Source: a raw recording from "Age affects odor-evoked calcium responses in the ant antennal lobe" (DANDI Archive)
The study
The authors image the antennal lobe of living clonal raider ants (Ooceraea biroi) by volumetric two-photon microscopy, to ask whether odour coding differs between young, nurse-like ants (about two weeks old) and older, forager-like ants (about two months old). The collection uses five general odorants and two alarm pheromones, at 3% or 48% in paraffin oil, and the solvent.

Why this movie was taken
It is one recording of many, not chosen for what it shows. A 61-day-old worker (clonal line B; ie1-DsRed, ObirOrco-QF2, 15xQUAS-GCaMP6s) is given 48% propionic acid, a general odorant, triggered from 2.4 to 7.4 s. GCaMP6s reports calcium in Orco-positive olfactory sensory axons in the glomeruli. Right antennal lobe; up is lateral, right anterior, though the picture may be rotated or mirrored. Top: mean of 4 planes 25-70 µm deep; bottom: mean of 4 planes 85-130 µm deep. Left: fluorescence, contrast set separately per row; right: dF/F against the first 3 volumes (dark grey none, brighter a rise, black a fall). 40 volumes, 1.21 s apart, 0-47.18 s; 0.385 µm per pixel. Planes were aligned in x and y only, so depth motion can give flicker or mottling; bleaching is uncorrected. Glomeruli outside these planes are missed.

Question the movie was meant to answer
Does calcium in the antennal lobe change around the odour stimulus, and if so where, when and for how long?

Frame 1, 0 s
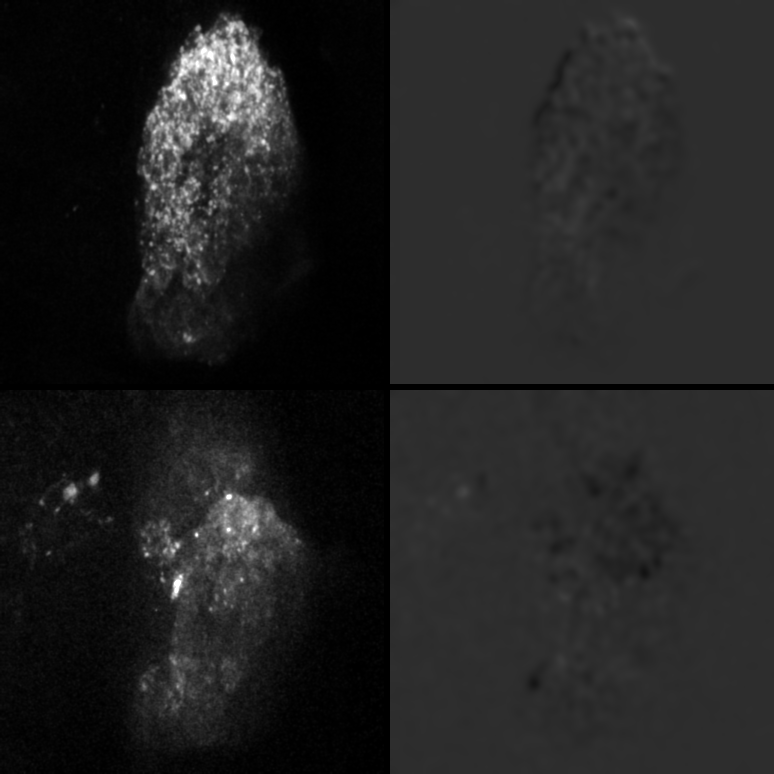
The antennal lobe is the ant's first olfactory relay, and here it is at rest before the odour arrives. Olfactory sensory neurons in the antenna send axons into the lobe, where, as known from other work, neurons sharing an odorant receptor generally converge on the same glomerulus; clonal raider ants have about 500 glomeruli. Odour opens receptor–Orco channels, spikes travel to the axon terminals, and calcium enters as transmitter is released onto projection neurons and local interneurons. GCaMP6s reports that presynaptic calcium, slowly enough to outlast the spikes; the postsynaptic cells are unlabelled. Propionic acid at 48% will test which glomeruli respond, and whether their calcium follows the stimulus or outlasts it.

The sensory axons pack the superficial lobe with dense, punctate terminals, brightest laterally if the stated orientation holds. Deeper, labelled terminals look dimmer and sparser, with a small separate cluster and beaded processes outside the main neuropil. This resting brightness reflects reporter amount, axon density and depth as well as calcium, so it does not rank activity. No glomerulus stands out in dF/F: the faint deep darkening is a small deviation from a baseline that includes this volume, probably motion or baseline fluctuation rather than inhibition.

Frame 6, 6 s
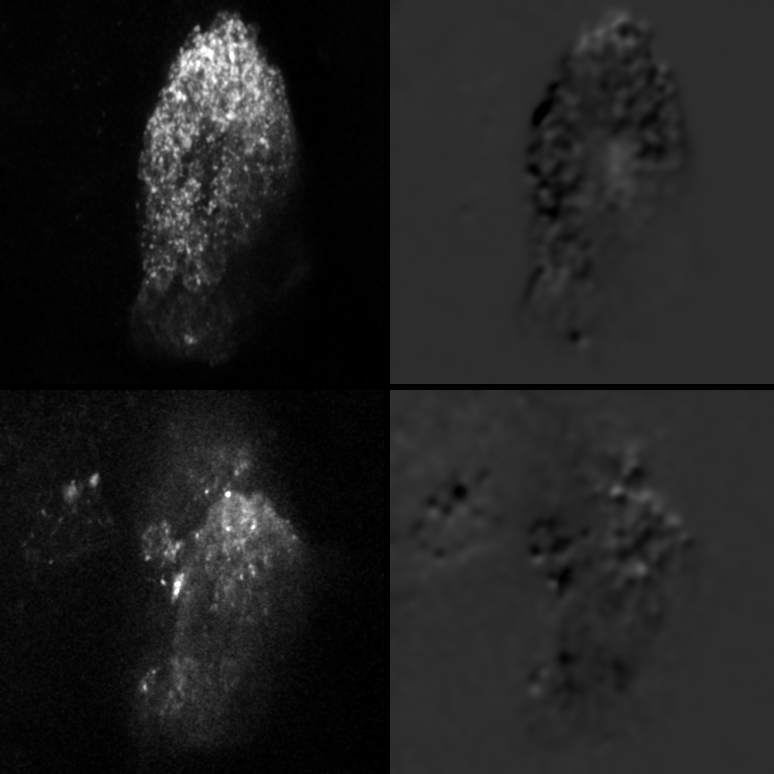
The sensory axons may be starting to answer the odour in one restricted part of the superficial lobe. A smooth dF/F rise about 14 µm across, close to the size of a glomerulus, has appeared in the sparsely labelled centre, toward the presumed anterior side, about 3.6 s after the trigger. It was not evident in the preceding volumes, and raw fluorescence there steps up by about a fifth between 5 and 6 s while the tissue just around it does not. Its even, patch-like form would fit calcium entering the terminals of one or a few neighbouring glomeruli whose receptors detect propionic acid, with the lag reflecting odour delivery and the slow rise of GCaMP6s. One volume cannot establish this; persistence would.

Most other changes look mechanical. Superficial terminals show intermingled bright and dark points, falls are already gathering along the posterior edge from 4–5 s, and the beaded processes outside the deep neuropil fade in raw fluorescence, as expected if tissue shifted in depth, so the dark areas are not good evidence for inhibition. The deep lateral rise is also doubtful: it begins in the last baseline volume, around the trigger, peaks near 4 s, then breaks into mottling. No lobe-wide calcium rise is visible.

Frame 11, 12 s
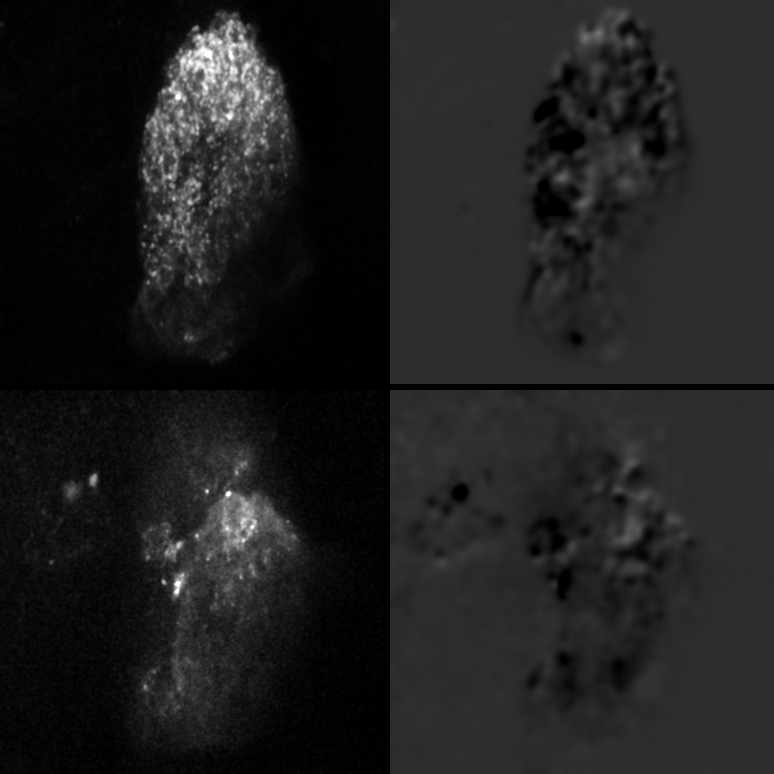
The sensory axons in the central superficial patch now look like the best case for an odour response. The rise peaks at 7 s, about 15–20% above rest, as the odour command ends; it has roughly halved by 11 s but is still visible at 12 s, nearly 5 s after the command. It stays centred on the same spot and shrinks rather than spreads, although it becomes grainier. That single rise and decay fits calcium in the terminals of one or a few glomeruli, prolonged by lingering odour and slow GCaMP6s.

Displacement remains a rival, because the lobe is moving throughout. Rounded, roughly glomerulus-sized falls on the presumed posterior side of the superficial lobe, already present at 5–6 s, deepen steadily to 12 s, while the deep lateral cluster brightens in a mottled pattern from about 8 s and the small projection beside it brightens at 10 s and dims again. In raw fluorescence, superficial terminals are rearranged and streakier, favouring a depth shift. Yet this drift is gradual and lasting, whereas the patch rises abruptly and subsides, and changes elsewhere in the superficial lobe do not account for it. Reduced spontaneous firing in some axons remains possible for the falls. The lobe as a whole still shows no broad calcium rise.

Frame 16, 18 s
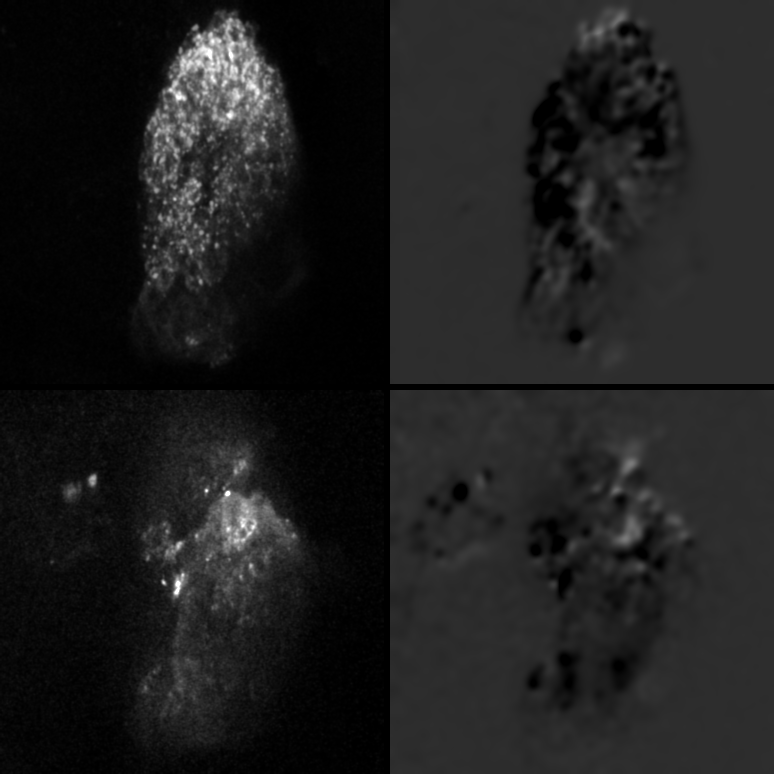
The sensory axons show no new stimulus-locked calcium rise, and the central patch subsides. It is back near its resting brightness by 14–16 s, 7–9 s after the command ended, a decay compatible with terminal calcium clearing. The thin streaks reaching medially at 18 s become evident only as the patch disappears; they fit displaced axon terminals and need not be part of the same event.

The superficial falls continue to deepen gradually from 13 to 18 s, joining along the presumed posterior edge and extending into the lateral and anterior lobe. In raw fluorescence the same terminals separate into clusters with dark gaps, as if the planes now cut the glomeruli at another level. Slow drift, perhaps with some bleaching, is therefore likelier than inhibition spreading among sensory axons, though presynaptic inhibition cannot be excluded.

Deep in the lobe, the small lateral projection brightens at 13 s, dips at 15 s and recovers, while the adjoining cluster holds about 25% above rest as its puncta come into sharper view. These late rises beside mottled tissue are probably motion too.

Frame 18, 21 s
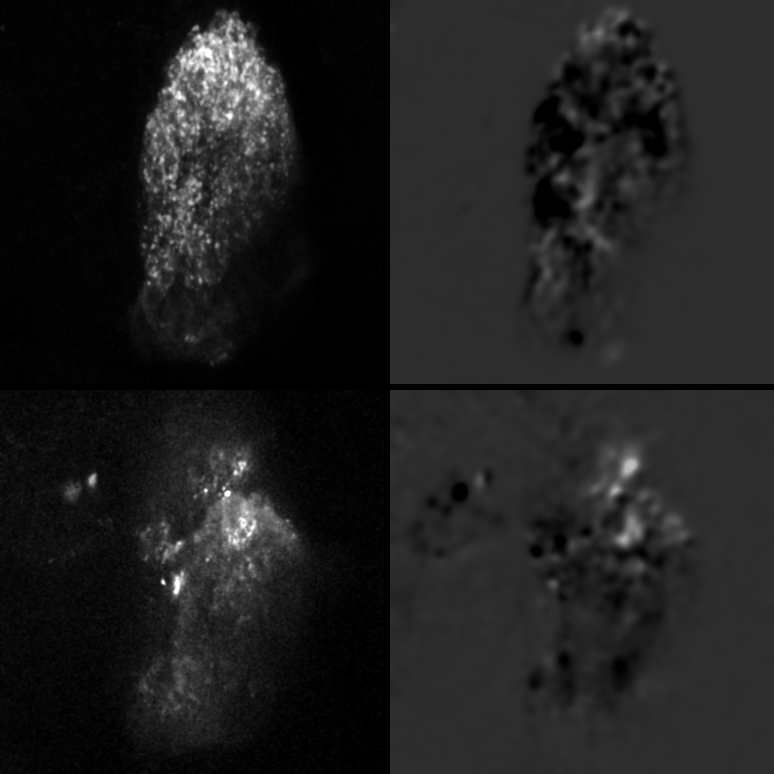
The sensory axons deep in the lobe show a stronger lateral signal, but its timing does not favour an odour response. The small lateral projection brightens sharply between 18 and 19 s and stays bright at 21 s, more than 13 s after the command ended. More of its puncta become visible in raw fluorescence, and the adjoining deep lateral cluster also brightens, to well over a third above rest. Late or spontaneous calcium entry into these axons is possible. Yet the deep neuropil as a whole brightens by about 6% in the same step, and falls at the brightest posterior process, the small posterior cluster and the medial end all weaken slightly, while the outlying beaded processes stay faded. Displacement bringing different axons into the sampled planes explains these scattered, simultaneous changes more simply.

Superficially, the falls persist along the posterior edge and in the anterior-lateral lobe with modest reshaping, and the medial streaks strengthen. Such lasting, patchy falls still fit a depth offset better than a brief inhibitory episode. No broad odour-timed calcium rise has appeared.

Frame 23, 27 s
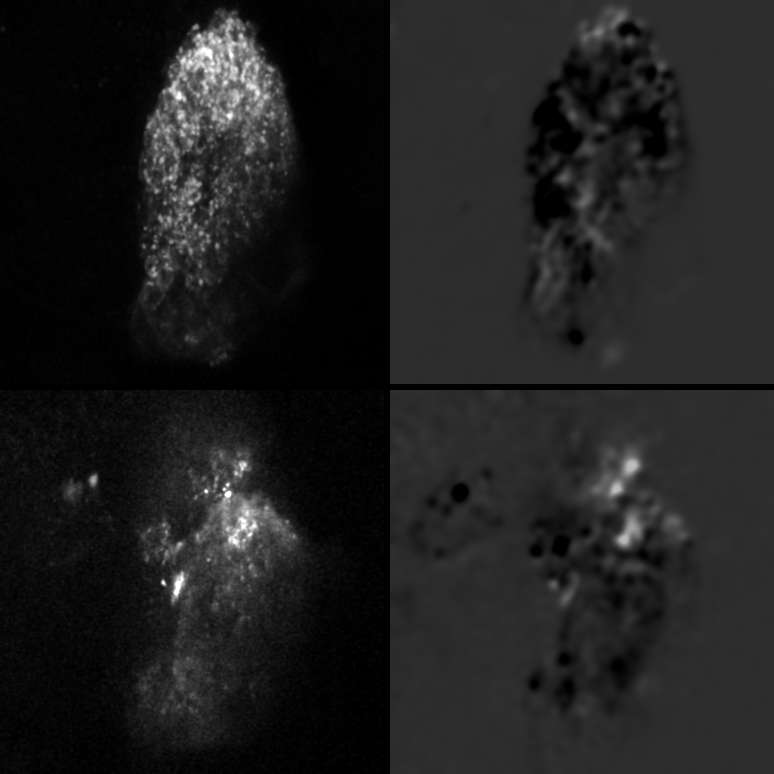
The sensory axons give no new odour-locked response, and the lobe seems to have settled into an altered but fairly steady state almost 20 s after the command ended. Superficially, the posterior and anterior-lateral falls and the central streaks keep nearly the same outlines throughout. This plateau fits a lasting depth offset and weakens progressive bleaching as the main cause, although sustained suppression of spontaneous firing cannot be excluded.

Deep in the lobe, the small lateral projection dims at 22–23 s, brightens at 24 s, dips at 25 s and recovers by 27 s, so the bright signal I noted at 21 s was not a steady plateau. The adjoining lateral cluster varies more weakly alongside it. Repeated spontaneous bursts could do this, but small tissue movements, perhaps from breathing or muscle activity, are likelier. A thin rise beside the brightest deep posterior process, clear from 22 s, probably also reflects displacement, since it sits against a fall at a sharply bright structure.

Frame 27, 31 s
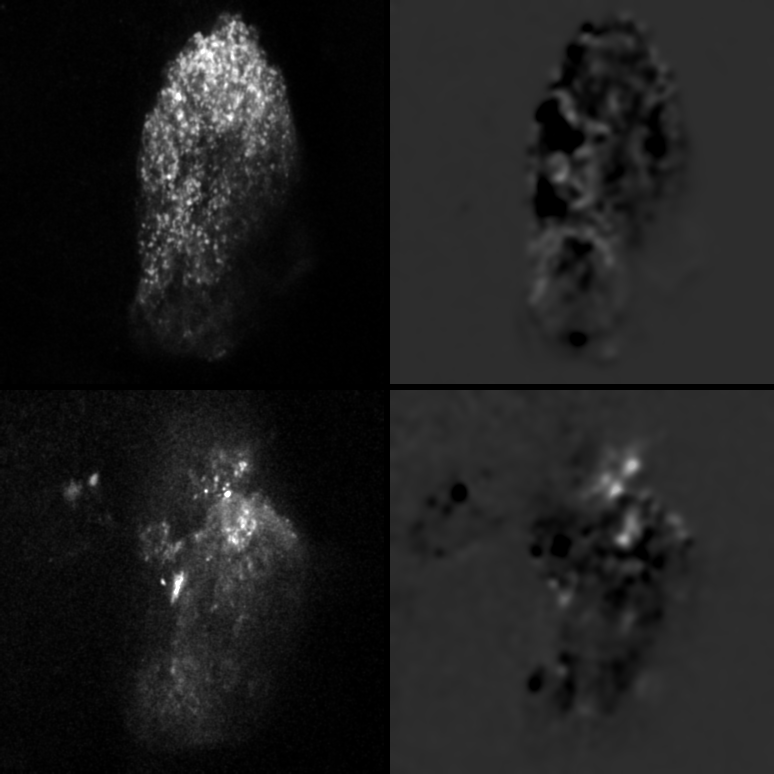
The sensory axons show no new odour-locked calcium response more than 20 s after the command ended, but the lobe appears to be moving again, so the steady state I described at 27 s was short-lived. Superficially, terminals rearrange abruptly between 27 and 28 s: the faint rise at the lateral tip vanishes and is a fall by 29 s, while the medial terminals change from streaks to a thin, curved rise around a darker core. This pattern weakens at 29–30 s and is clear again at 31 s, as raw fluorescence thins toward the anterior and medial lobe. Calcium entry at the rim of a glomerulus could look similar, but coordinated, partly reversible changes at distant sites more probably mean that the planes are cutting the neuropil at shifting depths.

The posterior falls persist. Deep in the lobe, the lateral projection is strongest at 28 s and weaker at 29 s, while the adjoining cluster stays raised; the rise beside the bright posterior process rounds up, then fades by 31 s. These differing time courses do not suggest a shared odour drive.

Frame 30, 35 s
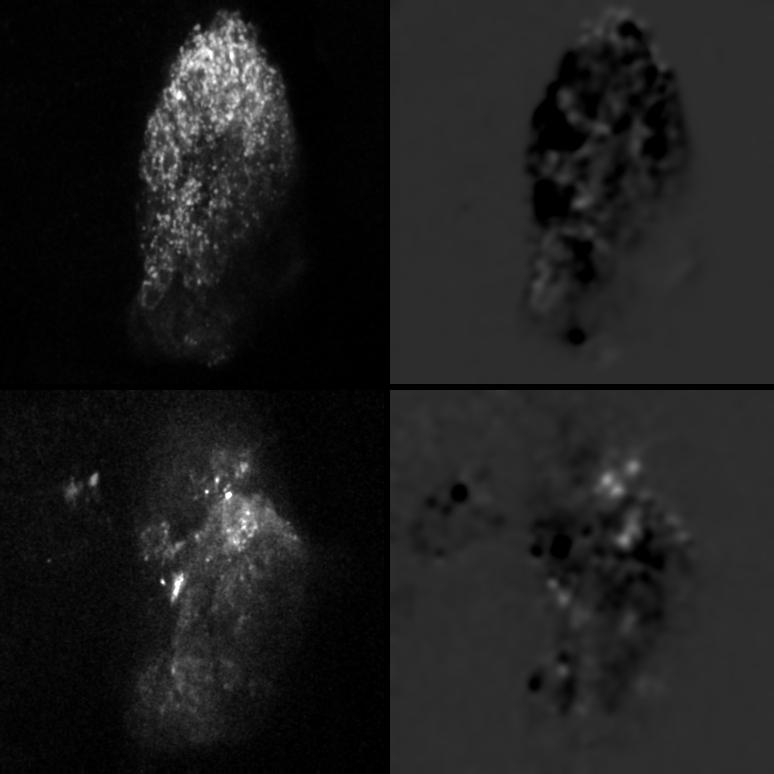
The sensory axons still give no odour-locked calcium response nearly 28 s after the command ended, and the lobe appears to shift in depth again, mostly between 34 and 35 s. In that step, superficial falls deepen and widen along the posterior edge and through the lateral and anterior lobe, while a thin rise returns at the lateral tip. The medial curved rise, already losing its anterior limb by 34 s, shrinks to a posterior-medial patch.

Raw fluorescence helps explain this: the terminals there now outline a small loop with a dim core. In honeybees, sensory axons end mainly in the outer cortex of each glomerulus; if that holds here, a small depth change would turn a filled disc into a ring, with rises beside falls. Widespread inhibition would not readily redraw these outlines.

Deep in the lobe, the lateral projection stays bright through 34 s, then dims in the same step. That shared timing favours motion over decaying calcium, though a spontaneous burst ending remains possible.

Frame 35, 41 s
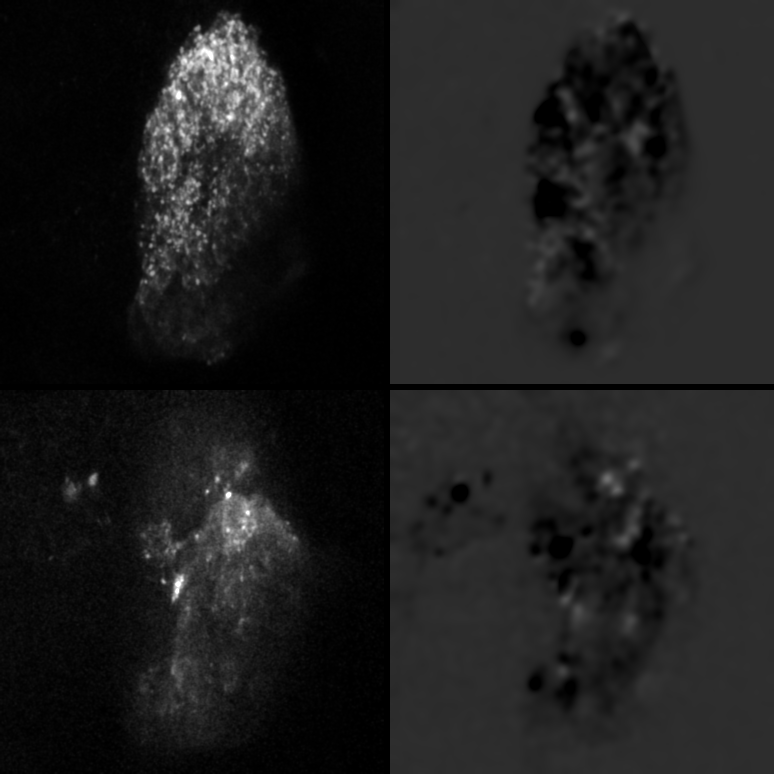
The sensory axons still show no sustained odour-locked calcium change nearly 34 s after the command ended; what remains is a displaced lobe that keeps jittering. The deep lateral projection is the clearest case: its puncta dim at 36 s, brighten at 38 s, dim at 39 s, brighten at 40 s and dim again at 41 s. The neuropil just medial to it brightens and dims in the same volumes, by a few percent. GCaMP6s usually decays too slowly to follow such volume-by-volume reversals fully, and bursts in a few axons would not carry their neighbours with them, so the tissue is more probably moving in and out of the sampled depths, perhaps with breathing or muscle movement.

Superficially, the large posterior fall shrinks at 38 s, returns at 39 s and breaks up again by 41 s, when the medial terminals also lose their loop-like outline. Sustained inhibition would not readily come and go this way. A small rise also appears in the anterior lobe at 36 s, just lateral to the early central patch, and stays nearly constant to 41 s. It arrives as a step after the 35 s shift and does not decay, so it too is more likely displaced terminals than a returning response. The deep falls near the beaded processes and along the posterior side persist.

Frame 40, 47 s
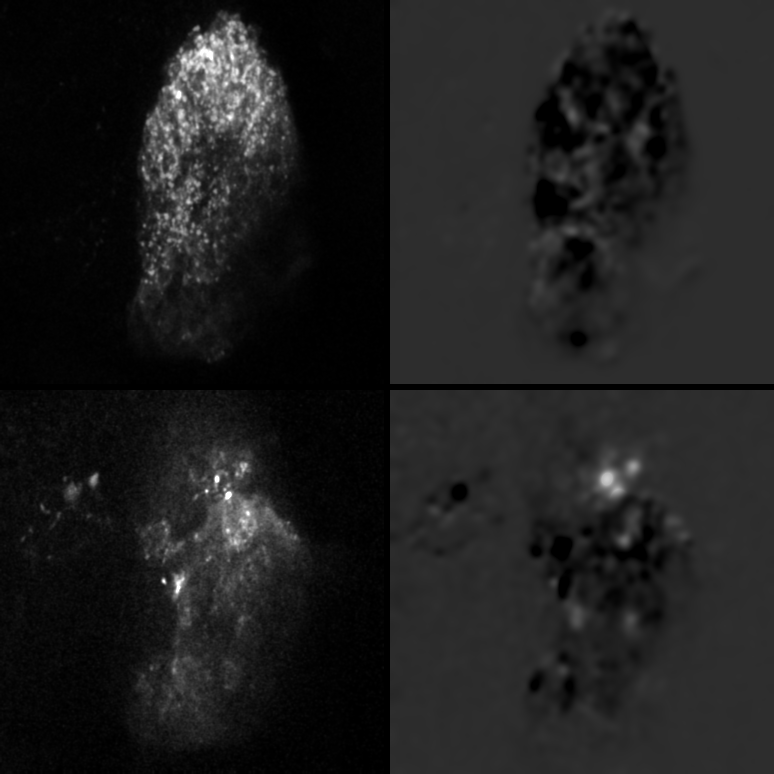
The sensory axons end the recording without any lasting odour-locked response, almost 40 s after the command ended. Deep in the lobe, the lateral projection brightens at 42 s, dims to 45 s and is bright again at 46–47 s, continuing the reversals that suggest movement more than repeated calcium entry. Beaded processes outside the neuropil partly reappear in raw fluorescence, and superficial terminals now resemble their resting pattern more closely than they did at 25 s; this recovery supports shifting depth over bleaching or lasting inhibition, although the superficial lobe is still about 10% dimmer overall.

The central superficial rise, from 6 s to about 12 s, remains the one probable odour response, unproven without repeats or a solvent trial. In another old worker given the same odour, one glomerulus deep in the anterior-lateral lobe more than doubles its fluorescence from about 5 s and stays bright for tens of seconds, so Orco-positive axons can report this odour, and the response here is weaker and briefer or lies mostly outside the planes. Some may also be unlabelled: adult *Drosophila* avoid short-chain acids mainly through Ir8a-coupled ionotropic receptors, although larvae need Orco to be attracted to propionic acid (PMC5660182).

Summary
Sensory neurons in the ant's antenna send odour signals along axons to antennal-lobe glomeruli, where calcium enters the terminals as transmitter is released. GCaMP6s reports this presynaptic calcium in Orco-positive axons. At 0 s, dense terminals filled the superficial lobe, with sparser ones deeper. During odour (2.4–7.4 s), a smooth rise about 14 µm across appeared at 6 s in the sparsely labelled central-anterior superficial lobe, peaked at 7 s at about 15–20%, halved by 11 s and was gone by 14–16 s. From about 4–5 s, falls developed posteriorly, deepening and spreading gradually into the lateral and anterior lobe by 18 s. Most persisted, changing shape as terminals were redrawn in raw fluorescence, so they probably reflect depth displacement rather than inhibition. Deep in the lobe, a lateral projection brightened weakly at 4, 10 and 13 s, strengthened at 19–21 s, then fluctuated until the end; the adjoining cluster climbed from about 8 s to roughly 50% at 24 s and sank back almost to rest. Beaded processes outside the neuropil faded early and partly reappeared by 47 s. No lobe-wide calcium rise accompanied the odour.

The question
Probably yes, but weakly and in one place. The central superficial patch starts 3.6 s after the trigger, peaks as the command ends and lasts about 8 s, and movement seen elsewhere in the superficial lobe does not explain it; calcium in one or a few glomeruli is the likeliest cause, with moderate confidence from a single trial. In another old worker given the same odour, one glomerulus deep in the anterior-lateral lobe more than doubled from about 5 s and stayed bright for tens of seconds, so both site and strength differ here. The strongest rises, in the deep lateral projection (21, 24, 28, 34 and 42–47 s), came too late and fluctuated too irregularly to assign to the odour. The lasting falls are not good evidence for inhibition. Weak responses, glomeruli outside these planes and Orco-independent axons remain untested.

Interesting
First, the deep lateral projection brightens and dims repeatedly between 13 and 47 s, and late in the recording the neighbouring deep neuropil follows it volume by volume. Movement through the sampled depths is therefore likelier than spontaneous bursts in a few sensory axons. Confidence in the fluctuation is high, in its cause moderate. Faster imaging with a calcium-insensitive reference fluorophore in the same axons, or blocking spikes with tetrodotoxin, would separate them.

Second, terminals at the superficial posterior edge form a rim around a dim core, about 10 µm across, visible at 0 s and clearer at 31–35 s; a similar loop appears medially at 35 s. Sensory axons may occupy the outer glomerulus, leaving the core to other neurites, as in honeybees. Confidence is moderate, since a gap between glomeruli could look similar. Staining synapses and projection neurons in fixed lobes would test it.

Third, labelled beaded processes lie posterior to the deep neuropil, apparently separate from it, at 0 and 47 s. They could be sensory axons running outside the lobe or off-target reporter expression. Confidence in their presence is high, in their identity low. Tracing antennal axons with dye and staining for Orco would identify them.

